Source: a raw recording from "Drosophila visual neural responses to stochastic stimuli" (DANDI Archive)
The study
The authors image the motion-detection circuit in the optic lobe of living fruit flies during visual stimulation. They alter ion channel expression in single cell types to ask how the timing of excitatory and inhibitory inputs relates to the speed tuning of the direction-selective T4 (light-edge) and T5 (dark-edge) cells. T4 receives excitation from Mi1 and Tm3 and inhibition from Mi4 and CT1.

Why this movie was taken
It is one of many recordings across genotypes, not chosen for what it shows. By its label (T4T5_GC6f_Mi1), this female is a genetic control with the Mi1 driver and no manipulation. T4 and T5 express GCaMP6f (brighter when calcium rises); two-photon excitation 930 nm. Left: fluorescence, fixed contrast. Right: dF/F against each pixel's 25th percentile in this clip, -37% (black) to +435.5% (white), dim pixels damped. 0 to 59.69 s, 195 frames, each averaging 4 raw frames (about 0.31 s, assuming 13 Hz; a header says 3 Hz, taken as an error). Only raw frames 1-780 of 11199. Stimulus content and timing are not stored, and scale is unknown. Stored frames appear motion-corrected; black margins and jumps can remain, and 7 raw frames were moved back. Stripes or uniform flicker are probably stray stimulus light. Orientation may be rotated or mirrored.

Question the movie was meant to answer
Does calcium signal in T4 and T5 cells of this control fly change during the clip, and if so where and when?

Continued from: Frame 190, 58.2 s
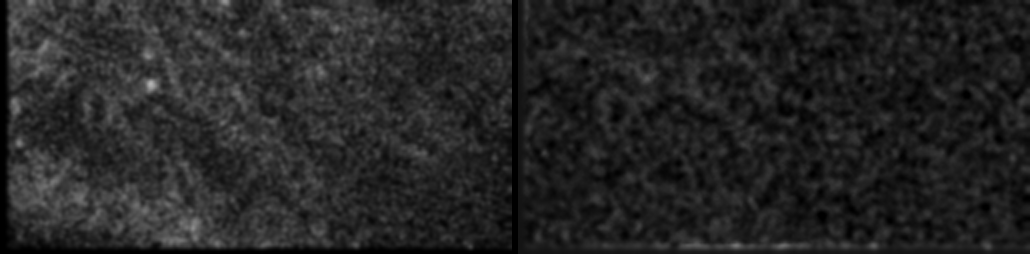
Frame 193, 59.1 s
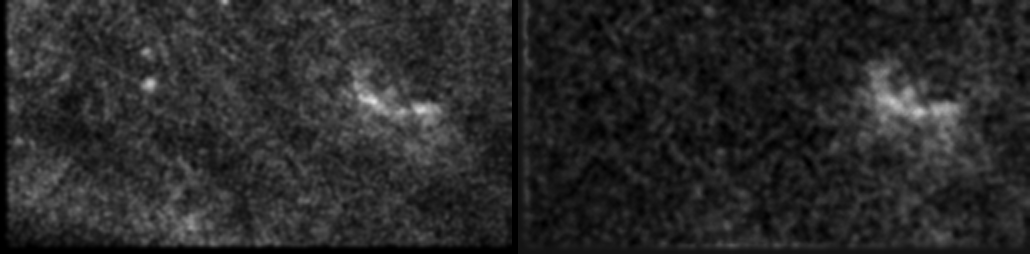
T4 and/or T5 cells begin another strong calcium response, in the same far group of arbors that opened the first one. They are still at baseline at 58.5 s. By 58.8 s a lobed patch with a diffuse skirt has risen, and by 59.1 s that patch stays raised while activity spreads toward the two small spots, forming a brighter, knobbly arc. The knobs could be varicosities or terminals of several cells, with out-of-focus neighbours adding the haze. The dense neuropil stays quiet.

The patches at 58.8 and 59.1 s lie where those at 10.8 and 11.1 s lay and appear in the same order, so these cells are again recruited in the direction of the first response. Growth beyond a site that remains active suits depolarization recruiting retinotopic neighbours, as a moving edge would. Both spots hold their places and the inactive tissue keeps its resting texture, which argues against drift or a depth change.

Two other control flies also respond at this time, with their activity again moving as it did near 11 s. A stimulus sequence returning to an earlier direction is therefore much likelier than spontaneous activity.

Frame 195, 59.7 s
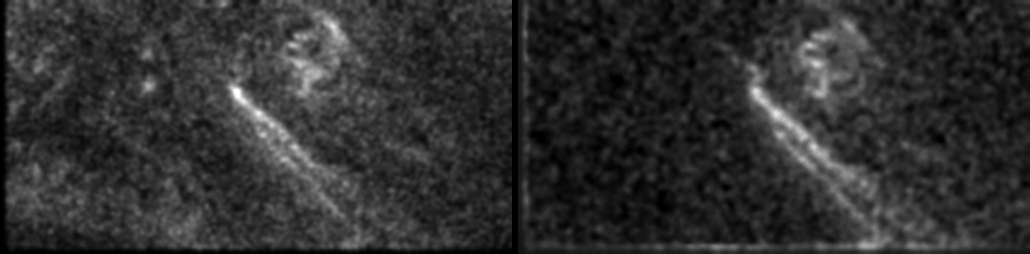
The T4 and/or T5 response strengthens sharply, then passes to neighbouring neurites, and the clip ends with it still under way. By 59.4 s the active arbors have brightened several-fold into a convoluted, lobed patch nearer the two small spots, with oblique strands leading away from it. By 59.7 s the patch has sunk to a broken ring with about two-fifths of its peak rise, while a closely spaced, beaded pair of neurites, probably axons, lights up still nearer the spots. The dense neuropil remains quiet.

The first response passed through the same patch and then the same axon pair, at 11.4 and 11.7 s, with the same 0.3 s between them. Such a close repeat, 48 s later, strongly favours cells recruited in retinotopic order, as by an edge moving the same way again. In the first response the dense neuropil fired next, so its silence here probably reflects only the end of the clip.

Both spots hold their places, arguing against sideways drift. A depth change would have to recur with identical timing to explain the handover, so it is an unlikely cause.

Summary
T4 and T5 cells turn the relative timing of excitation and offset inhibition into direction-selective depolarization, which admits calcium and brightens GCaMP6f. Here they were mostly quiet, with five travelling responses. From 10.8 to about 15 s, activity began in arbors far from the dense neuropil, passed across roughly parallel neurites, filled arbors in the dense neuropil (12.6-13.5 s) and left at its margin. From 22.5 to 25.2 s a weaker response took the same direction. From 31.7 to 35.1 s a strong response crossed the same tissue in the opposite direction, from the dense neuropil to the far arbors. At 45.5-47.1 s a brief response, mainly along neurites of a different course, moved toward the same far side. At 58.8 s a strong response restarted in the far arbors and repeated the opening of the first until the clip ended. Weaker signals at 48.0-54.5 s may be calcium or focal change. Edges moving first one way and then the other past retinotopic neighbours, followed by calcium clearance, are the likeliest explanation.

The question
The movie answers it largely. Calcium signal clearly changes: dF/F rises several-fold at 10.8-15 s, 31.7-35.1 s and from 58.8 s, locally along one neurite at 45.8-46.2 s, and more weakly at 22.5-25.2 s, against flat fields such as 10.5, 31.1 and 44.3 s. The first and last strong responses start in the far arbors, the middle one in and beside the dense neuropil, and each sweeps across the field at roughly a fifth to a quarter of its width per second. Two other control flies respond at nearly the same times and also reverse direction between the 23 s and 33 s responses, so the activity is almost certainly locked to a stimulus, although no stimulus record is available. The movie cannot show which cell type, layer or preferred direction responded, or how the Mi1-driver control compares with manipulated flies.

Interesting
1. The response at 31.7-35.1 s retraces the first in reverse: the pattern at 32.6 s closely resembles that at 13.2 s. This fits opposite motion directions crossing one retinotopic map. Confidence is high for the reversal and moderate for the cause, which stimulus logs would settle.

2. Both directions activate much of the same tissue, although each T4 or T5 subtype prefers one direction (PMC7069908). The subtypes may be intermingled here, as expected of dendritic neuropil, or lie in layers too close to resolve. Confidence is low to moderate. Subtype-specific drivers or a volume scan across the lobula plate layers would test it.

3. Within each direction, one response is strong and another weak (11 and 23 s; 32 and 46 s), and the weak response at 46 s uses neurites at a different angle. Different edge polarities, driving T4 or T5, or different motion axes could do this. Confidence is low. Separate light and dark edges in four directions, shown repeatedly, would distinguish them.

